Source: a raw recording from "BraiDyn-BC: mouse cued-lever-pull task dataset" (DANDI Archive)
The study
A shared dataset in which 25 water-restricted, head-fixed mice were trained over 15 sessions to pull a lever with the right forelimb within 1 s of a tone and hold it for a water drop, while activity across the dorsal cortex was imaged.

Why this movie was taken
It is one excerpt of many sessions, collected to relate cortex-wide activity to movement and learning; it was not chosen for what it shows. Awake female VGluT1-Cre::Ai162 mouse VG1-GC#54, 129 days old, training day 15. GCaMP6s in excitatory neurons reports population calcium, imaged through intact skull. Olfactory bulbs at top, visual cortex at bottom, left hemisphere on the left. Left panel: blue-excited fluorescence, fixed contrast. Right panel: blue minus violet dF/F against each pixel's 25th percentile in this clip, -4.8% (black) to +19.6% (white); some blood-flow signal remains on vessels. 199 frames, about 0.3 s each (9 raw frames averaged), 0-59.4 s; spatial scale not recorded. Tones (0.2 s): 3.9, 13.2 s (pull too short, no water); 18.9, 32.7, 48.4 s (successful). Water: 19.2, 33.1, 48.7 s. Pulls and licks also occur outside trials; longest pull 32.9-37.1 s.

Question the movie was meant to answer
Where and when does dorsal cortical activity change, if at all, around tones, pulls, water, licking and other movement?

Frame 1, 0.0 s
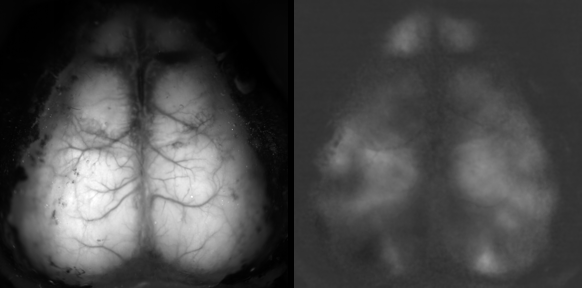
The film looks down through intact skull on an awake mouse's dorsal cortex: frontal motor areas behind the olfactory bulbs, then somatosensory cortex, with retrosplenial cortex along the midline and visual cortex at the back. Excitatory neurons carry GCaMP6s, which brightens when spiking and synaptic input raise their calcium. Each patch therefore pools many cell bodies and their processes, mostly superficial, and the indicator's slow decay plus 0.3 s averaging will smear brief events. In mice generally, the left motor and somatosensory forelimb areas chiefly serve the right forelimb, although movement and licking often engage both hemispheres. The experiment asks how these areas change around tones, pulls, water and spontaneous movement in a trained animal.

The first tone is 3.9 s away, yet the cortex is not silent. Calcium is moderately raised on both sides in central somatosensory cortex, probably including limb and trunk territory, and in the olfactory bulbs, the left more strongly. A compact patch in posterior visual cortex is brightest on the right, while medial frontal and retrosplenial cortex stay near their baseline. This roughly bilateral pattern fits spontaneous activity or body movement and perhaps sniffing, but a single frame cannot distinguish these. The sharp vessel outlines partly reflect residual blood-flow signal.

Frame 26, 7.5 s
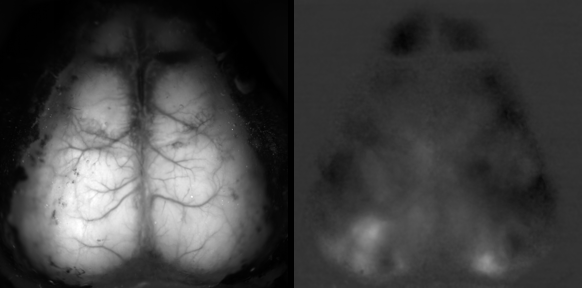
Body-related cortex switches on together on both sides just after the tone, against a background of visual activity that drifts independently of the trial. Somatosensory calcium has already fallen by 1.2 s, while visual cortex stays active in shifting patches: strongest laterally on the right at 2.4 s, when retrosplenial cortex also rises modestly, and now in the left lateral and right posteromedial parts.

During the unrewarded tone itself (3.9 s) frontal and limb cortex stay at baseline. They rise by 4.2 s, once the short pull (4.0-4.6 s) has begun, peak at 4.5-4.8 s as the lick sensor is touched, and have subsided by 6.3 s. Far lateral cortex, probably mouth territory, is strongest (about 14%), lateral visual cortex joins in, and the bulbs rise weakly and later. The timing suits pulling and licking at least as well as the tone, and the two limb areas are equally active, without a bias toward the right forelimb's hemisphere. A brief midline vessel signal at 4.5 s means blood volume or motion adds to the peak.

The bulbs and lateral cortex now sit below their usual low level, perhaps from reduced sensory drive, as recorded body movement is slight, though residual blood-flow signal could contribute. Visual activity probably follows arousal or visual input independently of the task.

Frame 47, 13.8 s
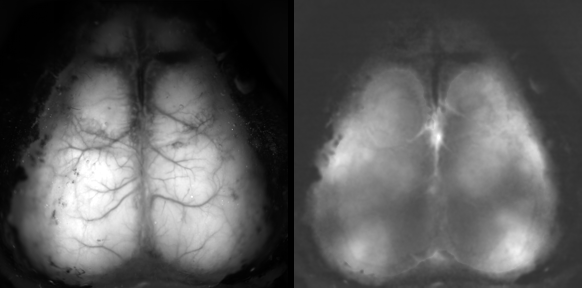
Excitatory populations across much of both hemispheres are now active together, 0.6 s after the second unrewarded tone. The rise begins at 13.5 s, as the short pull (13.5-14.0 s) begins, and not at the tone; by now the lick sensor is touched too. Calcium is far higher than at 12.6 s in frontal motor and lateral somatosensory cortex, probably including face and forelimb territory, and in lateral visual cortex, especially on the right. Retrosplenial cortex rises less and the olfactory bulbs stay near baseline. Without a clear left forelimb bias, this fits an orofacial, whole-body or arousal response accompanying the pull, although tone-evoked activity could contribute.

The brilliant midline streak and its branches follow the sagittal sinus and its veins, so they probably reflect blood-volume change or brain motion rather than neuronal calcium, and some of the diffuse rise may share that origin.

A weaker frontal and somatosensory rise starts at 9.0 s, just after a brief uncued pull at 8.8 s. It is broad on both sides at first and then lingers in a right limb or trunk patch, fading by 11.7 s while visual cortex stays active. The pattern therefore needs neither tone nor reward, which strengthens the movement interpretation.

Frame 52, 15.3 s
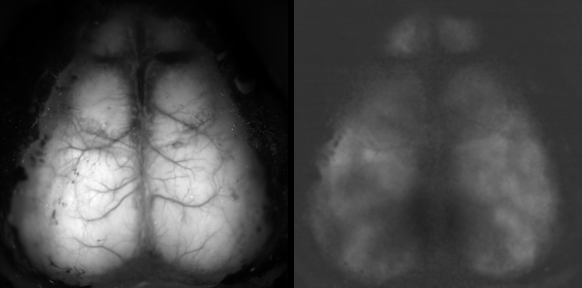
The post-tone surge peaks and collapses within about 1.5 s, and it is not one synchronous event. Lateral visual cortex peaks first, at 14.1 s on the right. Lateral somatosensory cortex, probably face territory, is strongest on both sides at 14.1-14.4 s, with a compact patch in right somatosensory cortex, perhaps limb or whisker territory, at 14.4 s. Limb cortex peaks last, at 14.7 s, as frontal motor areas fade, leaving weak somatosensory and visual activity by 15.3 s. Pull and lick contacts both end at 14.0 s, so the second of lingering signal may be largely slow indicator decay, with any later movement unrecorded. The strong right-hemisphere response again argues against a signal specific to the right forelimb.

Retrosplenial cortex darkens from 14.1 s while somatosensory cortex is still bright, so the surge is not a uniform brightness change. The sagittal streak also fades before cortical calcium does, which supports a largely neuronal source for the lateral patches.

The olfactory bulbs lag behind, brightening slightly from 14.1 s and continuing as cortex declines, strongest on the left by 15.3 s. Bulb population activity follows sniffing in awake mice even without odour (PMC3610170), so sniffing has probably increased, although breathing is not measured here.

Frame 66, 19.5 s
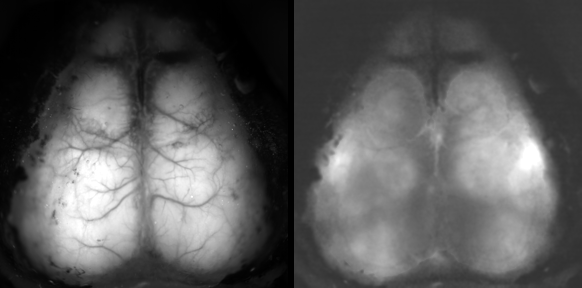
Between trials the cortex switches from somatosensory to visual activity, and the rewarded trial then recruits both hemispheres. By 15.9 s the surge has gone. Lateral somatosensory cortex and then the olfactory bulbs drop below baseline while visual cortex rises on both sides, extending into retrosplenial cortex and peaking near 17.4 s. Recorded body movement is minimal at 16-18 s, so the body is quiet; less sniffing is a guess.

A lateral patch in right somatosensory cortex, probably whisker territory, appears at 18.0 s, peaks at 18.3 s and holds to 18.9 s as visual cortex fades. It precedes both tone and pull, so probably reflects spontaneous whisking or a small postural movement.

Frontal cortex rises by 19.2 s, after the tone and pull onset at 18.9 s and as licking begins. At 19.5 s frontal and limb areas are active on both sides, more strongly on the right, because the new activity adds to the patch already there. The strongest calcium now lies further forward and lateral, probably in mouth territory, as expected while the mouse licks. The failed trial's similarly broad surge means reward is not required for it, though that trial included brief lick contacts. Sagittal vessel signal returns from 19.2 s, so some diffuse brightness may be vascular or motion-related.

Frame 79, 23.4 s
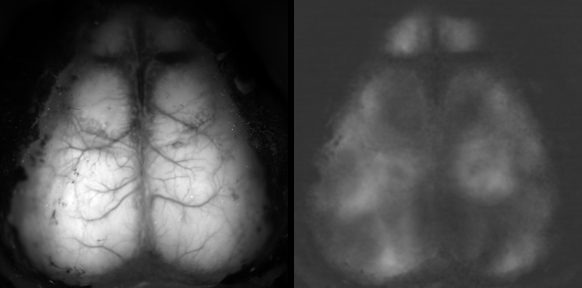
After the water, mouth and limb areas stay active for nearly 4 s, more than twice as long as after the failed trial, closely following the lick contacts recorded from 19.2 to 22.3 s. Calcium in the probable mouth territory peaks on the right at 19.8-20.1 s, declines as licking stops, and is near 4% by 23.4 s. Recorded body movement is also very high at 20-22 s, so licking is not the only possible drive.

Limb somatosensory cortex outlasts it. A compact left patch becomes brighter than its right counterpart at 21.6-22.5 s, the first hint of a bias toward the right forelimb's hemisphere. The pull ended at 20.0 s, so this may reflect paw repositioning or lever contact rather than the rewarded pull. Retrosplenial cortex stays low throughout.

By 23.4 s frontal activity has largely subsided and limb cortex is moderate on both sides, while left posteromedial visual cortex, strongest at 22.8-23.1 s, is also fading. The olfactory bulbs, weakest at 20.7 s, climb slowly during licking and more clearly by 22.8 s. They again lag behind frontal and mouth activity, perhaps as sniffing resumes. The sagittal vessel signal fades by 22.8 s while limb cortex is still bright, so that activity is probably neuronal.

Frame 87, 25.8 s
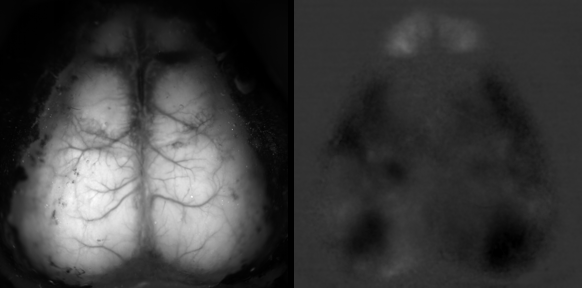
An uncued pull with licking sends activity across both hemispheres, followed by a deep quiet, with no tone or water in this interval. Activity dips at 23.7 s, when right posterior visual cortex is already below baseline. The lever is pulled at 23.9-24.3 s and licked at 24.0-24.3 s; calcium then rises again in frontal, mouth, limb and visual areas, peaking at 24.3-24.6 s. Movement is therefore the likeliest driver, with an arousal shift possible alongside it. Frontal cortex fades first, by 24.9 s, while left posterior visual cortex stays strongest. Midline vessel signal at 24.0-24.3 s suggests motion or blood volume adds to the onset, but the cortical rise outlasts it.

By 25.8 s lateral frontal cortex, visual cortex on both sides and a small left limb patch have sunk below baseline. Excitatory drive has probably fallen together there, though delayed blood-volume change could deepen the loss.

The olfactory bulbs stay raised throughout, so they follow their own drive, perhaps sniffing, rather than simply opposing cortex.

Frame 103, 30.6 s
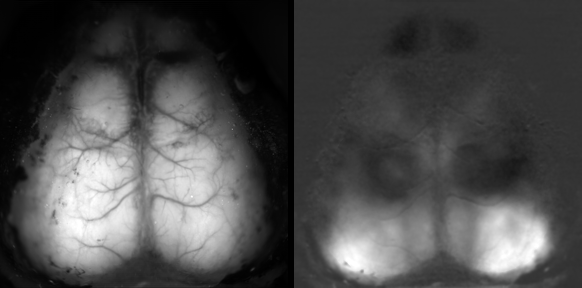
Visual cortex swings from its deepest low so far to a very strong bilateral peak with no tone, water or lever pull at that moment, so this change is internally generated or driven by something outside the task. Lateral visual areas are most depressed at 27.3 s and patchily active by 29.7 s. They then surge within 0.9 s, most strongly laterally on both sides, while retrosplenial cortex rises moderately in step. An arousal shift, eye movement or visual input could all do this. Such a fast, regional rise is probably mainly neuronal, though faint vessel edges suggest slight motion or blood-volume change.

Before that, somatosensory cortex fires twice. At 26.7 s it is strongest in a right posterolateral patch, probably whisker territory, without any recorded pull. At 28.2 s it is broader and includes frontal cortex, just after a brief uncued pull at 27.9 s, again without a left bias. By 30.6 s limb cortex and the olfactory bulbs lie below baseline and recorded body movement is very low, repeating the 15.9-17.4 s pattern. This is consistent with visual activity rising when the body is quiet; reduced sniffing remains a guess.

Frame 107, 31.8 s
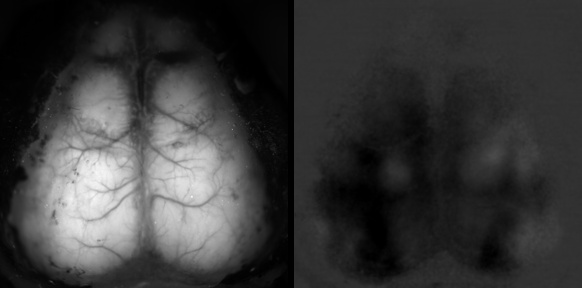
Visual cortex collapses from its bilateral peak to below baseline within 1.2 s, leaving much of the dorsal cortex unusually quiet just before the next tone. Medial visual and retrosplenial activity fades with it, while the far lateral visual patches persist to 31.5 s, longest on the right. By 31.8 s the deepest loss is in left lateral and posterior cortex. As at 25.8 s, a widespread low follows a strong surge. Baseline here is only each area's lower-quartile level in this clip, so a quiet cortex can fall below it as calcium decays; reduced excitatory drive or delayed blood-volume change may deepen the low, and active suppression need not be involved.

Somatosensory cortex is not uniformly silent. A compact left limb patch strengthens by 31.2 s, alongside weak frontal spots on both sides; a right patch, lying further forward and laterally, follows and is slightly brighter by 31.8 s. Small postural or paw movements could explain this, although the lever is not pulled and recorded body movement is low; with the tone still 0.9 s away it cannot be a response to the cue. The olfactory bulbs meanwhile recover to baseline, perhaps as sniffing resumes.

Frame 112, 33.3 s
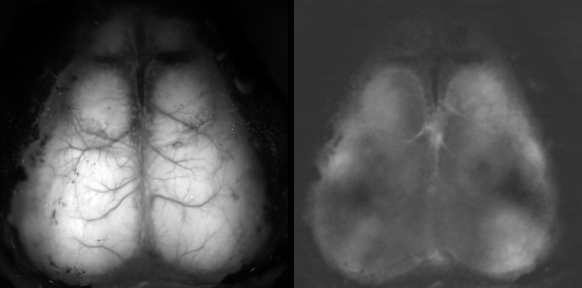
The second successful trial begins from marked quiet in limb cortex, and frontal cortex then switches on shortly after the tone, as the pull begins. The limb patches vanish by 32.1 s, and by 32.4-32.7 s limb somatosensory cortex on both sides lies deep below baseline, with the olfactory bulbs also low. Recorded body movement was very low up to 32 s, so the mouse is probably still; reduced sniffing is a guess. Right visual cortex and both medial visual areas rise meanwhile, but left lateral visual cortex stays depressed, so visual activity can be strongly one-sided.

At 33.0 s frontal cortex and the probable mouth territory rise on both sides, just after pull onset (32.9 s), while limb cortex is still low. By 33.3 s the far lateral strip, probably mouth territory, is strong, matching lick contacts that start at 33.2 s. Limb cortex is only slightly above baseline, with no left bias although the pull has begun, and left visual cortex has recovered. Tone, pull, water and licking fall too close together to separate. The sagittal vessel signal returns at 33.0 s, so motion or blood volume probably contributes to the diffuse rise.

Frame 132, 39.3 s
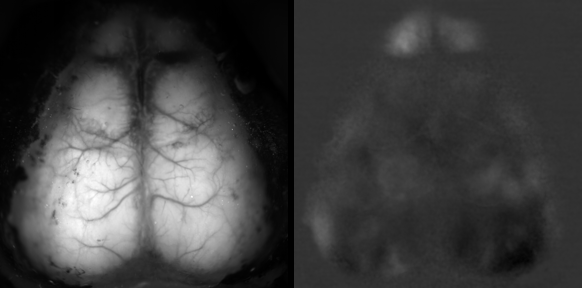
Limb cortex engages during the long pull rather than at its start, and shows the clearest left bias so far. It recovers by 34.2 s and is strong on both sides by 35.4 s. At 36.0-37.2 s a compact left patch clearly exceeds its right counterpart (about 13% against 9% at 36.3-36.6 s), as expected if holding the lever drives sensory feedback from the right forelimb. Posture or hindlimb bracing could contribute, since recorded body movement is high and the patch may include hindlimb territory. After release at 37.1 s the bias shrinks and is gone by about 37.8 s; by 39.3 s little activity remains.

The probable mouth territory stays active until about 37.8 s, more strongly on the right, closely matching lick contacts that continue to 37.6 s. The neighbouring right whisker territory sits slightly below baseline at 34.2 s, and visual cortex falls by 35.4 s, to below baseline on the left and to about baseline on the right, so recruitment is selective.

The olfactory bulbs begin rising at 36.3-36.6 s, while licking and limb activity are still strong, and stay raised; sniffing may have resumed. Limb patches outlast the sagittal vessel signal, which fades by 37.8 s, supporting a neuronal source.

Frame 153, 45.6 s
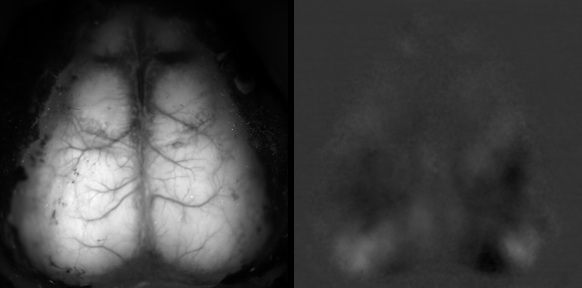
With no tone or water, activity passes from visual to somatosensory cortex and back, and three brief uncued pulls (41.4, 42.9, 43.6 s) fall within this interval. Visual cortex activates first on the left (40.2 s), then on both sides (41.4 s), with a weak right whisker-territory rise after the first pull. It fades by 42.6 s, when retrosplenial and medial limb and motor areas fall below baseline.

Limb and probable whisker territories start to rise on both sides at 43.2 s, after the second pull, peak at 43.8 s after the third and hold to 44.4 s, slightly more strongly on the right, with only weak frontal activity. The sharp somatosensory borders and absent sagittal streak point to neuronal calcium. The pulls or accompanying whisking and posture could drive it, yet there is no bias toward the right forelimb's hemisphere, and no licks are recorded. Right visual cortex meanwhile sinks to a deep low, perhaps through reduced drive or suppression.

The olfactory bulbs stay raised through both phases, weakening the earlier link between visual activity and reduced sniffing. By 45.6 s the bulbs are near baseline, lateral somatosensory cortex lies below it, and lateral visual patches have returned.

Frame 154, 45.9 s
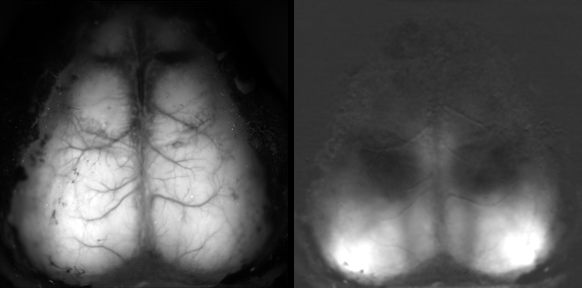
Visual cortex on both sides fires almost at once, jumping within one 0.3 s step from weak lateral patches to its strongest surge so far, 2.5 s before the next tone. Even the right posteromedial part, deeply depressed at 45.6 s, joins in, while the lateral patches exceed the display range. Retrosplenial cortex rises moderately in the same step, with a weaker extension forward along the midline. A less active band separates it from visual cortex on each side.

Such a synchronous, symmetrical rise suggests a shared drive: a change in light, an eye movement or blink, or an arousal shift. It resembles the 30.6 s peak and, again, is neither tone- nor reward-evoked, and no pull or lick accompanies it. Limb and trunk somatosensory cortex dips slightly below baseline on both sides, as do the bulbs, and recorded body movement is low, so the body is quiet. Fine vessel edges suggest slight brain motion, but the regional pattern points mainly to neuronal calcium.

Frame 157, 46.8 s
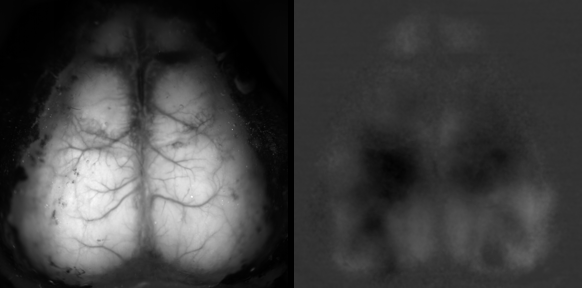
The visual surge is brief, midline association cortex peaks one step later, and limb cortex is pushed further down. By 46.2 s lateral visual calcium has halved, while retrosplenial cortex, already raised at 45.9 s, brightens a little more and a patch of medial frontal cortex, probably secondary motor, appears on both sides. In mice, retrosplenial cortex connects with visual cortex and with secondary motor cortex (PMC12014379), so activity may spread along these pathways, although a shared arousal input acting with different delays could look the same. All these areas fade together by 46.5-46.8 s, leaving only weak posterior activity at 46.8 s.

Limb and trunk cortex sinks on both sides just as the midline areas peak and keeps falling as they fade, which argues against a uniform brightness change. Reduced body feedback in a quiet mouse or active inhibition could explain it, with delayed blood volume perhaps adding. By 46.8 s the low is deeper on the left, where a small visual patch also falls below baseline. The olfactory bulbs rise slightly then, so sniffing may be resuming, still 1.6 s before the tone.

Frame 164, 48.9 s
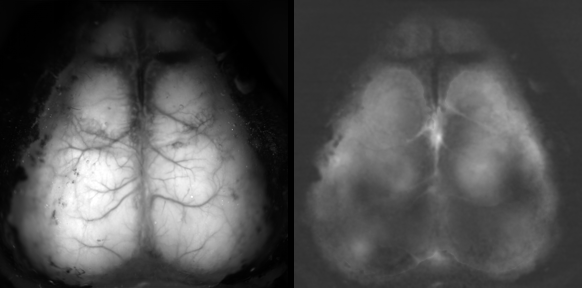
Limb cortex leaves a deep bilateral quiet before the tone, so this part of the trial's activity is not cue-evoked. Its calcium bottoms out at 47.1-47.4 s, while right lateral visual cortex briefly brightens. By 48.0 s limb cortex is back near baseline, with weak frontal activity first on the left (47.7 s), and a faint right limb patch is visible by 48.3 s. No pull or lick is recorded yet and body movement is still low, so this may be a small paw adjustment or preparation; in other mice limb and motor cortex change seconds before self-initiated pulls (PMC9671502). Medial visual cortex meanwhile falls to a deep low on both sides.

After the tone at 48.4 s and pull onset at 48.5 s, frontal cortex strengthens on both sides by 48.6 s. At 48.9 s, 0.2 s after water and as lick contacts begin, the lateral strip that probably includes mouth territory joins in, and visual cortex recovers. The right limb patch exceeds the left, opposite to a simple right-forelimb signal; left-limb bracing could explain it. The sagittal vessel signal returns from 48.6 s, so motion or blood volume probably inflates the diffuse rise.

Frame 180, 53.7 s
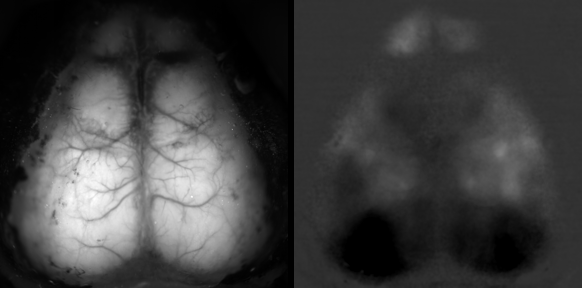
After the water, mouth and limb cortex stay active together for about 4 s, closely following lick contacts that continue from 48.9 to 52.6 s, while recorded body movement reaches its highest level. Frontal, limb and probable mouth territories peak at 49.2-49.8 s, with frontal cortex stronger on the right, while the neighbouring whisker territory stays low. The mouth strip remains strong on the right to 52.5 s. When the lever is pulled again (51.7-52.6 s), left limb cortex rises above the right (about 11% against 8% at 51.9-52.2 s), a small, brief repeat of the left bias seen in the long pull; by 52.5 s the sides are nearly equal. Limb patches are still bright on both sides at 52.8 s, after the sagittal vessel signal has gone, so they are probably neuronal.

Visual cortex does the reverse: a right posterior patch fades after 50.4 s, the left side drops below baseline by 51.9 s, and by 53.7 s parts of both sides pass the display's lower limit, as they did at 27.3 s. Suppression or lost visual drive may underlie this, with delayed blood volume adding. The bulbs rise again from 51.6-51.9 s, before licking ends, perhaps as sniffing changes.

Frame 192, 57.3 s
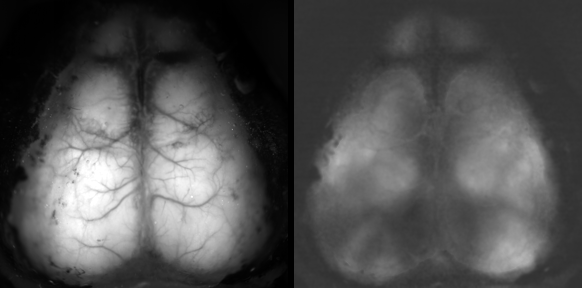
Visual cortex rebounds one-sidedly from its deep low, and an uncued pull is then followed by a broad surge in both hemispheres, more than 8 s after the last water. At 54.3 s limb and mouth activity has faded and most cortex is quiet. Weak lateral visual patches and a modest midline retrosplenial rise follow by 54.9 s. Right visual cortex is then strong from 55.5 s, while left posteromedial visual cortex stays depressed and recovers only weakly. A brain-wide arousal change alone should not do this; unequal visual input or local circuit state is more likely.

A right posterolateral patch, probably whisker territory, appears at 56.1 s and stays active to 56.7 s while frontal cortex is still low. The lever is pulled at 56.9-57.2 s with a lick contact at 57.0 s, and from 57.0 to 57.3 s limb, lateral somatosensory and frontal areas become active on both sides, so whisking may have preceded the pull. No left-forelimb bias appears. Retrosplenial cortex stays comparatively low, and the sagittal streak is almost absent, favouring neuronal calcium, although faint vessel edges suggest some motion or blood-volume contribution.

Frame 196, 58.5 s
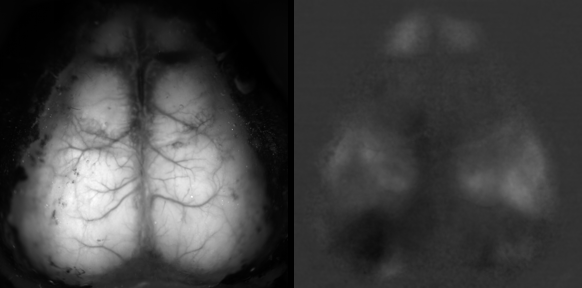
The surge that followed the uncued pull peaks and then contracts to somatosensory cortex, so its frontal part is short-lived while body-map activity lingers. Limb cortex is strongest at 57.6 s, slightly more on the right, 0.4 s after the lever is released. Frontal areas then fade quickly and are near baseline by 58.2-58.5 s. What remains is weak lateral somatosensory activity on both sides, plus right patches along the rear of the limb area, perhaps hindlimb or trunk, and in the probable whisker territory. That whisker patch brightened before the pull and is now among the last active areas, so whisking may have begun before the larger movement and continued after it.

Right visual cortex stays active to 58.2 s, then collapses within 0.3 s, while left lateral visual cortex falls below baseline. A medial frontal strip, mainly on the left, also dips. Reduced excitatory drive probably contributes, perhaps with blood-volume change. The olfactory bulbs stay raised, left more than right, so the loss is not a uniform brightness change; sniffing may be continuing.

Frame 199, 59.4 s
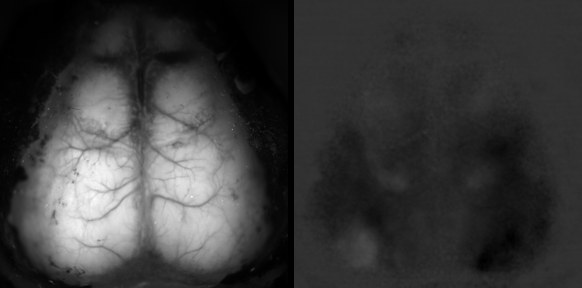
The surge that followed the uncued pull ends in widespread quiet, while the visual low switches hemispheres. Right visual cortex, near baseline at 58.5 s, drops far below it by 58.8 s. Left visual cortex recovers from its own low meanwhile, and a compact lateral patch is active by 59.1-59.4 s. A single arousal signal should not push the two sides in opposite directions, so unequal visual input or local circuit state remains more likely, although delayed blood volume could deepen the right-sided loss.

Lateral somatosensory cortex fades through 59.1 s and lies below baseline on both sides by 59.4 s, including the right probable whisker territory. Two small, faint, nearly symmetrical patches at the rear of the limb area, perhaps hindlimb or trunk, outlast it. Recorded body movement is very low, so they may be residual calcium or a slight postural adjustment rather than whisking. The olfactory bulbs return to about baseline by 59.1 s, perhaps as sniffing wanes; this time they fall with somatosensory cortex instead of opposing it.

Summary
Excitatory neurons across this mouse's dorsal cortex pass through shifting regional states, which GCaMP6s reports as slow, pooled calcium. Body-related states recruit frontal, limb and lateral somatosensory cortex, usually on both sides. They appear in every cued trial (from 4.2, 13.5, 19.2, 33.0 and 48.6 s), and most of those outside trials follow uncued lever pulls (9.0, 24.0-24.3, 28.2, 43.2-44.4, 57.0-57.6 s). Averaged over 2 s, frontal and probable mouth activity rises with recorded body movement (correlation about 0.7-0.9), whereas lateral visual activity does not. Probable mouth territory stays active roughly as long as licking continues. During the long pull, limb cortex strengthens late, with its clearest left bias at 36.0-37.2 s.

Visual cortex has its strongest bilateral surges when the body is quiet (30.6, 45.9 s), but it does not simply alternate with body areas: it can overlap with them (4.8, 13.8, 24.3 s) or become one-sided (32.1-32.7, 55.5-57.0 s). Retrosplenial cortex mostly stays modest, rising more with visual surges. The clip ends in widespread quiet at 59.4 s. The sagittal vessel signal accompanies nearly every lick bout, so blood volume or motion contributes to some diffuse brightness then.

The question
Partly. Dorsal cortical activity does change around trials: frontal and lateral somatosensory areas rise within about 0.2-0.6 s of each tone, in each case once a pull has started or is starting. Mouth and limb areas remain active after water (19.2-23.1, 33.3-37.8, 48.9-52.8 s), tracking licking. The failed trial at 13.2 s gives a surge as strong, so reward is not required; its shorter activity goes with much briefer licking. Tone, pull, water and licking fall too close together at 0.3 s sampling to separate, but uncued pulls give similar, generally weaker patterns without tone or water, so movement or associated arousal explains much of the activity. The left bias at 36.0-37.2 s fits right-forelimb feedback. It recurs briefly in the pull at 51.9-52.2 s, and a small one appears in some, not all, long pulls in two other sessions of this mouse, while short pulls often lack it or favour the right (18.9, 48.6 s). Three rewarded trials cannot address learning.

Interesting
1. The olfactory bulbs rise after frontal and mouth activity, with a lag near 0.6-0.9 s here, and often before licking ends (14.1, 21.0-22.8, 36.3, 51.6 s). Bulb activity can report sniffing (PMC3610170), so sniffing may change during or after movement. Confidence is moderate in the lag, which also appears in other sessions though its length varies, and low in the cause, since the bulbs also rise at other times. Recording respiration, then aligning bulb calcium to it and to licks, would test this.

2. Visual cortex sometimes differs sharply between hemispheres: right active and left low at 32.1-32.7 s, the reverse at 59.4 s. Unequal visual input or local circuit state could explain it. I am confident of the asymmetry, but blood volume may deepen the lows, which are measured against each area's lower-quartile level. Eye tracking, darkness and fuller haemodynamic correction would separate these.

3. In the visual surge at 45.9 s retrosplenial cortex rises too, peaking at 46.2 s when medial frontal activity appears and limb cortex falls. Activity may spread along visual-to-midline pathways, or a shared arousal input may arrive with different delays. Confidence is low, from one clear event; retrosplenial cortex showed no lag in the 30.6 s surge. Analysing many surges at full frame rate with pupil recording, then silencing visual cortex, would distinguish them.

